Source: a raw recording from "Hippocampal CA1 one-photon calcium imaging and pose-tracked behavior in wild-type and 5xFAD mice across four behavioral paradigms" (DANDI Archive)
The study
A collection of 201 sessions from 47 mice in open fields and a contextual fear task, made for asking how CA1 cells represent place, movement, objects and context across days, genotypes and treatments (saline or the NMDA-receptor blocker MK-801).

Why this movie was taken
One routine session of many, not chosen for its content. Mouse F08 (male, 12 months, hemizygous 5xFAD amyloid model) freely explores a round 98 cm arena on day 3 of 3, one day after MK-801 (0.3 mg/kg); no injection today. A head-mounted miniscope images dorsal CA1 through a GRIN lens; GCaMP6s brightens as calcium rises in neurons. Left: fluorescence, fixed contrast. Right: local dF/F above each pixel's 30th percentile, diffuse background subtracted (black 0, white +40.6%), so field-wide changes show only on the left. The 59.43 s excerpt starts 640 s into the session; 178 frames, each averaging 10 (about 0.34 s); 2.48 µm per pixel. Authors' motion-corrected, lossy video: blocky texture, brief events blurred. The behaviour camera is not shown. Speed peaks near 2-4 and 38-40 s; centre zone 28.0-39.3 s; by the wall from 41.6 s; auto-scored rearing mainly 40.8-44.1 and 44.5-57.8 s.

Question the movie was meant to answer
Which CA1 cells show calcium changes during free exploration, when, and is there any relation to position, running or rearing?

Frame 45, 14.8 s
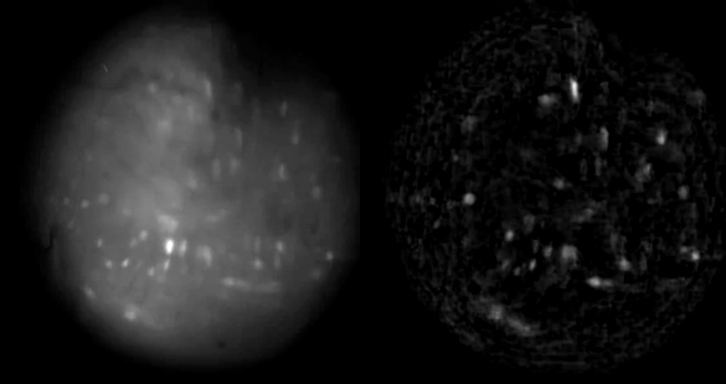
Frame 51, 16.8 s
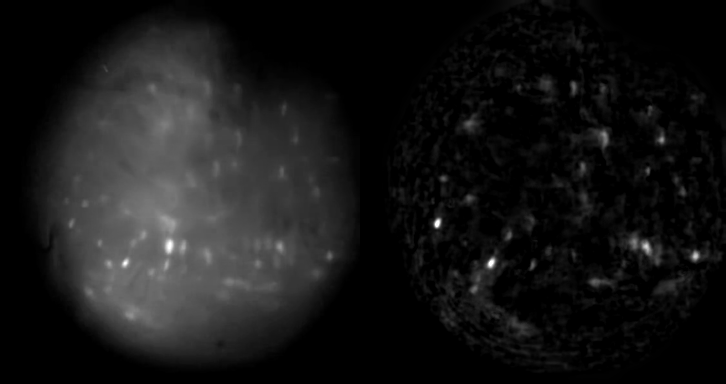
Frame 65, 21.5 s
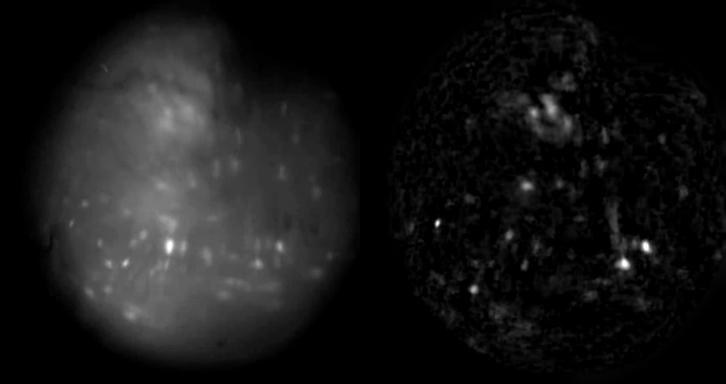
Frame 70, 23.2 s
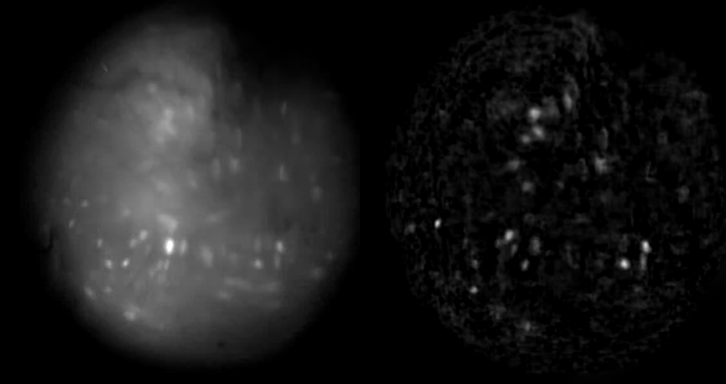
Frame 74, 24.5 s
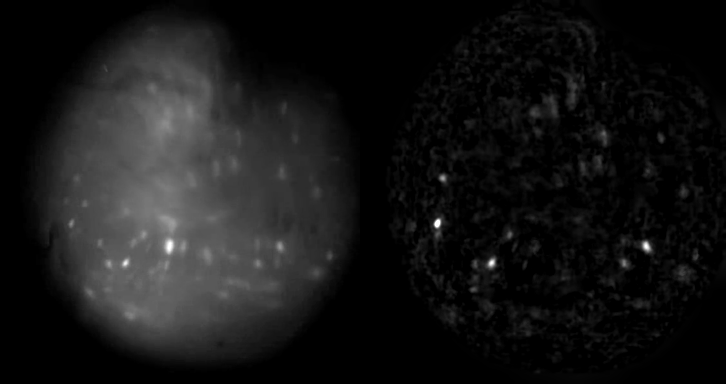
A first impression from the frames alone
The same three widely separated neurons light together twice, about 7 s apart, in different behavioural states. In the frames, the active maps at 16.8-18.5 s and 24.5-25.2 s show the same three compact cells at the same sites while most of the field is quiet. In the first bout the mouse is away from the wall. In the second it is at or leaving the wall and speeding up. The notes treat these cells singly and do not ask whether they form a unit. From about 30 s two of them strengthen again without the left-edge cell and with a new partner, the cell that climbed before centre entry. Inference: a recurring assembly with changing membership, driven by shared input, heading or an internal sequence, and not by zone or speed alone. The alternative is three independently active cells overlapping by chance, because each has slow decays and several bouts.

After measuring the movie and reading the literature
Three brain cells overlap twice, probably by chance
Three spots in a mouse's hippocampus are bright together twice about seven seconds apart, but the second time one of them is mostly still glowing from before, and 59 seconds of film show no more such overlaps than unrelated cells would give.

The decisive tests cannot be run here: whole-session traces, and co-activity after removing position, heading and speed. The tests that could be run came out against a recurring assembly.

The bright spots are real. Three of three cells are compact, sit at the same sites in both windows and appear in raw fluorescence. There is no motion, focus step or repeated frame at the key times.

'The same three cells light together twice' is only partly right. In the first bout they start one after another, at frames 46, 49 and 51. In the second all three start at frame 72, within the 0.34 s averaging, but the lower-right cell rises by only 7 units against 37 before, because it had stayed bright. Two of three cells make a large rise both times. The saturated active map hides this. The reader also missed a dim fourth cell, about 112 µm from the left-edge cell, that rises in both bouts.

Corrected for choosing a trio by eye, there is no excess. In this clip 1484 of 18,145 trios do as well as the reader's; shifted data give a median of 1400. The trio with the dim cell is better, with 5 trios as good, but shifted data give 0-7 (corrected p = 0.92). The best trio in the clip has p = 0.20. A planted strong trio ranked first; sensitivity to weak coupling was not measured.

Some measurements point the other way. Uncorrected, the reader's trio has p = 0.013, and its pair onset correlations are all positive and borderline (p about 0.05). The dim cell's onset correlations with the left-edge and lower-middle cells are 0.68 and 0.42 (p = 0.006 each). Shared tuning of these left-side cells therefore stays open.

The same mouse's fear-test movie shows the same field a month earlier. The trio does not recur: 0 of 1 movie (p = 0.39 for the reader's trio, 0.60 with the dim cell). The context differs and the left-edge cell's match is the weakest, so this is weak evidence.

The best explanation, by inference, is independent events with slow decays, overlapping and picked by eye (about 65%); shared place, heading or movement tuning is the main rival (about 23%). Cause is untested, and the conclusion covers this trio in this clip only, not CA1 assemblies in general: some other movies do show excess recurring trios. Such ensembles are already published (PMC12517686, PMC9640218), so nothing here is demonstrated as new. The dataset record, as far as read, does not mention the finding.

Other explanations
(1) Shared place, heading or movement tuning of A, B and E, with C incidental (about 23%). For: A-E and B-E onset correlations. Against: scored zones and speeds differ (bout 1 middle zone, 3-6 cm/s; bout 2 wall zone, 9-14 cm/s; metadata); zones do not give x-y position or heading, so untested.
(2) A recurring assembly with changing membership (about 7%). For: A-B-E among the top 5 of 18,145. Against: corrected p = 0.92; no recurrence in the fear movie. 'Changing membership' would fit almost any overlap.
(3) Field brightness, motion, focus or display artefact (about 5%). For: field peaks at frames 48 and 71. Against: 17 such peaks, no motion or sharpness step, compact shapes, multi-frame rise and seconds-long decay after local background subtraction.
(4) Optical cross-talk: unlikely for A, B, C (about 165-520 µm apart, from positions); A-E fire separately in the fear movie.
PROCESSING. Averaging 10 frames (0.34 s) can hide order, so the 'same frame 72' onset means within about 0.34 s. The saturated right panel, thresholded above a clip-based percentile, makes C's leftover signal look like a full second event: this did produce part of the finding. A 59 s excerpt, one of many, makes a two-bout coincidence easy to find. Processing did not create the A and B rises, which are in the left panel.

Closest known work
Nearest: PMC12517686 (opened at passages): voltage imaging; synchronous CA1 ensembles in locomotion and immobility during novel exploration. Same: CA1 cells co-active across behavioural states. Differs: 25 ms windows, about 40% of cells, jitter-tested. What is left as new here: nothing demonstrated; only one unproven example.
PMC9640218 (opened at passages): two-photon CA1 assemblies recruited by distinct sharp-wave ripples; ripples recorded, statistics over animals. 
PMC11653891 (opened at passages): miniscope hippocampal pair correlations and distances between co-active cells; stress manipulation, no recurring triplets.
PMC8775446 (opened at passages): CA1 place cells in free exploration; matched passages contain no assembly analysis.
PMC12405281 (not opened, abstract): one-photon imaging in 5xFAD during fear conditioning; altered calcium dynamics.

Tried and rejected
A first permutation script returned no output and was split and rerun. Motion, focus and repeated frames were rejected as the cause. Field brightness as a trigger: peaks occur by both bouts but are too frequent to be specific. A-E as a lasting pair: p = 0.12 by onset correlation, 0.098 by second-best joint rise in the fear movie. The first maximum-score null used only 6 shuffles and was replaced by 200; the onset-count nulls still rest on 40 (main) and 12 (others). Not possible: demixing, position, heading, whole session.

